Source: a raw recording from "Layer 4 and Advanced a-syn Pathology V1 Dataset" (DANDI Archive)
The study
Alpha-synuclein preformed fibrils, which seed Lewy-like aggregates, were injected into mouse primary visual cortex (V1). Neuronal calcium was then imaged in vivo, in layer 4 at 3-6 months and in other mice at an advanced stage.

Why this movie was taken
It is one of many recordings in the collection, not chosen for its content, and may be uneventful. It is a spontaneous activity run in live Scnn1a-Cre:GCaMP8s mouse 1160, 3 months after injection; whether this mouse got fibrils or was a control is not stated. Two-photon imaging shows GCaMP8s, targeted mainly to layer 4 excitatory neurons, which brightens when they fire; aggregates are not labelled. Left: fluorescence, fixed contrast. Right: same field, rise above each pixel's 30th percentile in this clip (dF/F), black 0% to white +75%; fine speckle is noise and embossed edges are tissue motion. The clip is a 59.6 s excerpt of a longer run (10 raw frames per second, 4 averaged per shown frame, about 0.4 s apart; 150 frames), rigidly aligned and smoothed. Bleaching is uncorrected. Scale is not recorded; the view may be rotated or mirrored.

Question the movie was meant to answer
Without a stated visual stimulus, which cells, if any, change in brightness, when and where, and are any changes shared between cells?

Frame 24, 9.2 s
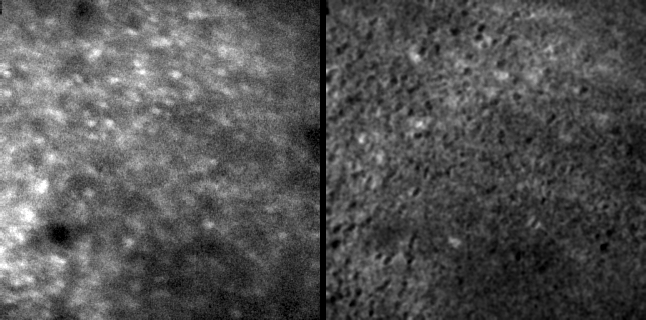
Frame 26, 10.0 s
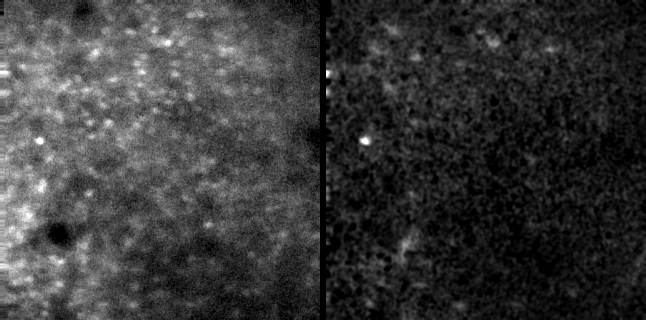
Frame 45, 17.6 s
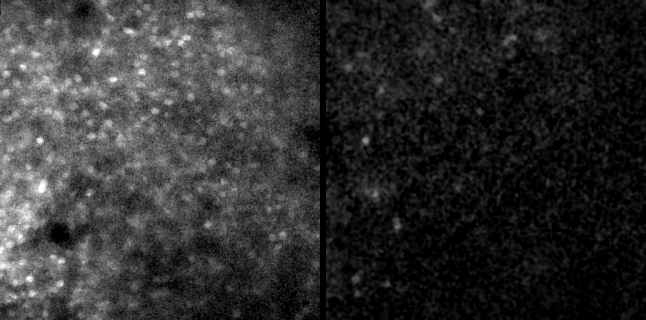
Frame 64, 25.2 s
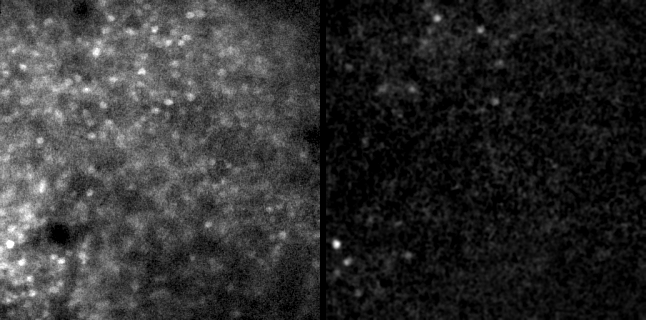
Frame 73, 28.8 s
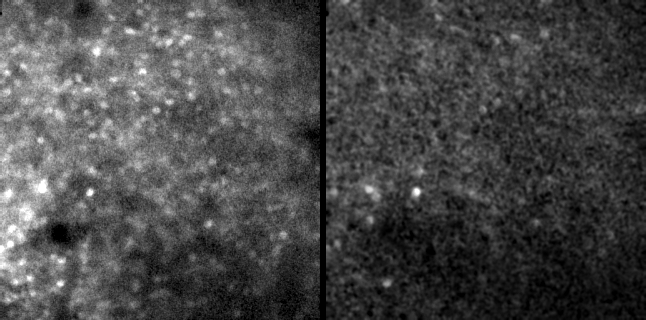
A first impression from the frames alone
Two dense-region neurons active together early and late both look like dark holes when other cells step up at 50.8 s. Seen: two somata bright in the 6.8-8.4 s set match, by position, two of those rising at 57.6-59.6 s. At 50.8 s, with the haze near its peak and about six other cells brightening, soma-sized dark spots sit at those two positions. One of the two also looks dark at 27.2 s, while the cell immediately beside it is bright. Inference: they may share an input or state that puts them in opposition to another subset, for example through local inhibition. Main alternative: added haze is a smaller fraction of a bright soma's baseline, so bright resting cells look relatively dark in dF/F. A small focal shift could do the same.

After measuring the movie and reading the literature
Dark neurons mostly a haze and normalisation effect
Two neurons that light up together seem to turn into dark holes when others fire, but their measured light does not drop: the haze around them rises more than they do, and dividing by each pixel's own baseline makes that look like darkening.

Tests that could not be run come first: the rest of the run, the unaveraged frames and any depth measurement were not available. One test went against a simple artefact account: of silent cells matched in resting contrast, only 3 of 75 (for A) and 4 of 18 (for B) look like holes at 50.8 s, none as deep.

Two layer 4 neurons, A and B, brighten together early and late. Their surround-subtracted light correlates at 0.85, where shifted versions never exceed 0.26. B also has an event without A near 42 s. Such co-activity is familiar in spontaneous visual cortex (PMC8376248); its cause is untested.

The holes are really in the picture. At 50.8 s B is the darkest and A the third darkest of 287 cells in the dF/F panel, both deeper than 969 random points.

Opposition is not supported. In 2 of 2 cells the light does not fall: each is about 15 units above baseline while the surround rises by about 41. The panel divides each pixel by its own baseline, so a soma bright at rest gains a smaller percentage from the same haze. A constant soma excess predicts about 63% of the relative deficit at 50.8 s. Across all six movies, brighter silent cells look relatively darker in hazy frames and not in the least hazy. A has holes at 8 of 12 quiet haze peaks and B at 7 of 10, against 0 of 55 and 0 of 60 low-haze quiet frames. Most of these peaks lie outside the 50.8 s event. Before 47.6 s, with haze removed, both relate weakly positively to the 12 cells that step up.

What dilution leaves: A and B take up haze with slopes of 0.83 and 0.89 against a typical 1.0, and with slopes fitted outside the event frame 128 still sits at z -1.76 and -2.11, among the nine lowest of 287. The excess nearly vanishes one frame either side, except B at -1.25. Silent bright cells keep their contrast, so field-wide focus loss is unlikely; small local axial motion is untested. Low haze uptake may be cell volume displacing neuropil (inference) or true network-locked suppression; these cannot be separated here.

Could processing make it? Yes: per-pixel 30th-percentile normalisation within a 60 s excerpt, which contains these cells' active periods, produces most of it; four-frame averaging and residual motion could add a one-frame dip. That surround signals can create false negatives is known (PMC5823956). No source paper was found. Treatment is not stated, so nothing here bears on synuclein. The claim covers these two cells only; the general haze effect covers the six movies.

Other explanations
1. Active suppression of A and B, by the 50.8 s group or whenever the local network is active. About 8%. For: the residual dip at frame 128; low haze slope; whole-clip correlation with the 12-cell step-up group -0.31 (A) and -0.25 (B), 1st and 3rd percentile. Against: raw light does not fall; before 47.6 s, in quiet frames, correlation with that group is -0.06 and +0.12, and +0.24 and +0.39 with haze partialled out. A suppression locked to haze itself cannot be told from low haze uptake here.

2. Focus shift or motion blur as main cause. About 7%. For: 0.4 px local residual shift at frame 128; the excess lasts one frame. Against: surround-subtracted fluorescence of silent bright cells keeps slope 1.04 on its quiet level, so no field-wide loss. Local axial movement is untested.

3. Baseline raised by a cell's own earlier activity. Minor contributor. Neighbour (174,63) looks like a hole when A is active, with raw fluorescence near its 23rd-46th percentile.

4. Saturation or noise. Rejected for the hole itself: about 0.1% of left-panel pixels saturated, and both holes are deeper than all 969 random points.

5. Co-activity: shared input, shared behavioural state or chance overlap of a few slow events. Not separable in one 60 s clip.

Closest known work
Nearest: PMC5823956 (FISSA, opened). Same: neuropil mixes into soma signals, and a reference to the surround can produce negative signals or transients. Differs: trace subtraction, not dark discs in a pixelwise dF/F movie. Left as new: only the small single-frame residue in two cells, unproven.

PMC8815790 (TUnCaT, opened): background fluctuations give false transients. Differs: false positives.

PMC8376248 (opened): coactive ensembles in spontaneous mouse visual cortex, tested by circular shift. Same kind as A-B. Differs: layer 2/3, long runs.

PMC10774145 (opened): photoactivated V1 ensembles suppress cells beyond 30 um. Makes inhibition plausible. Differs: driven ensembles.

PMC8643497 (opened): striatal fibril seeding, layer 2/3 somatosensory cortex, raised whisking-associated correlation. No dark cells in the passages read.

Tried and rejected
- Fall of raw light at the holes: not found in 2 of 2 cells.
- Field-wide focus loss at frame 128: not found.
- Opposition to the step-up group before 47.6 s: not found; signs positive after removing haze.
- Equally bright silent cells showing the same holes: mostly failed, 3 of 75 and 4 of 18, none as deep. So dilution alone was rejected as complete.
- My first slope fit included the event; refitted without it, z moved from -1.7/-1.5 to -1.76/-2.11.
- Negative control on low-haze frames: effect absent, as it should be.
- Could not be run: full 3000-frame run, unaveraged frames, axial motion, treatment group.

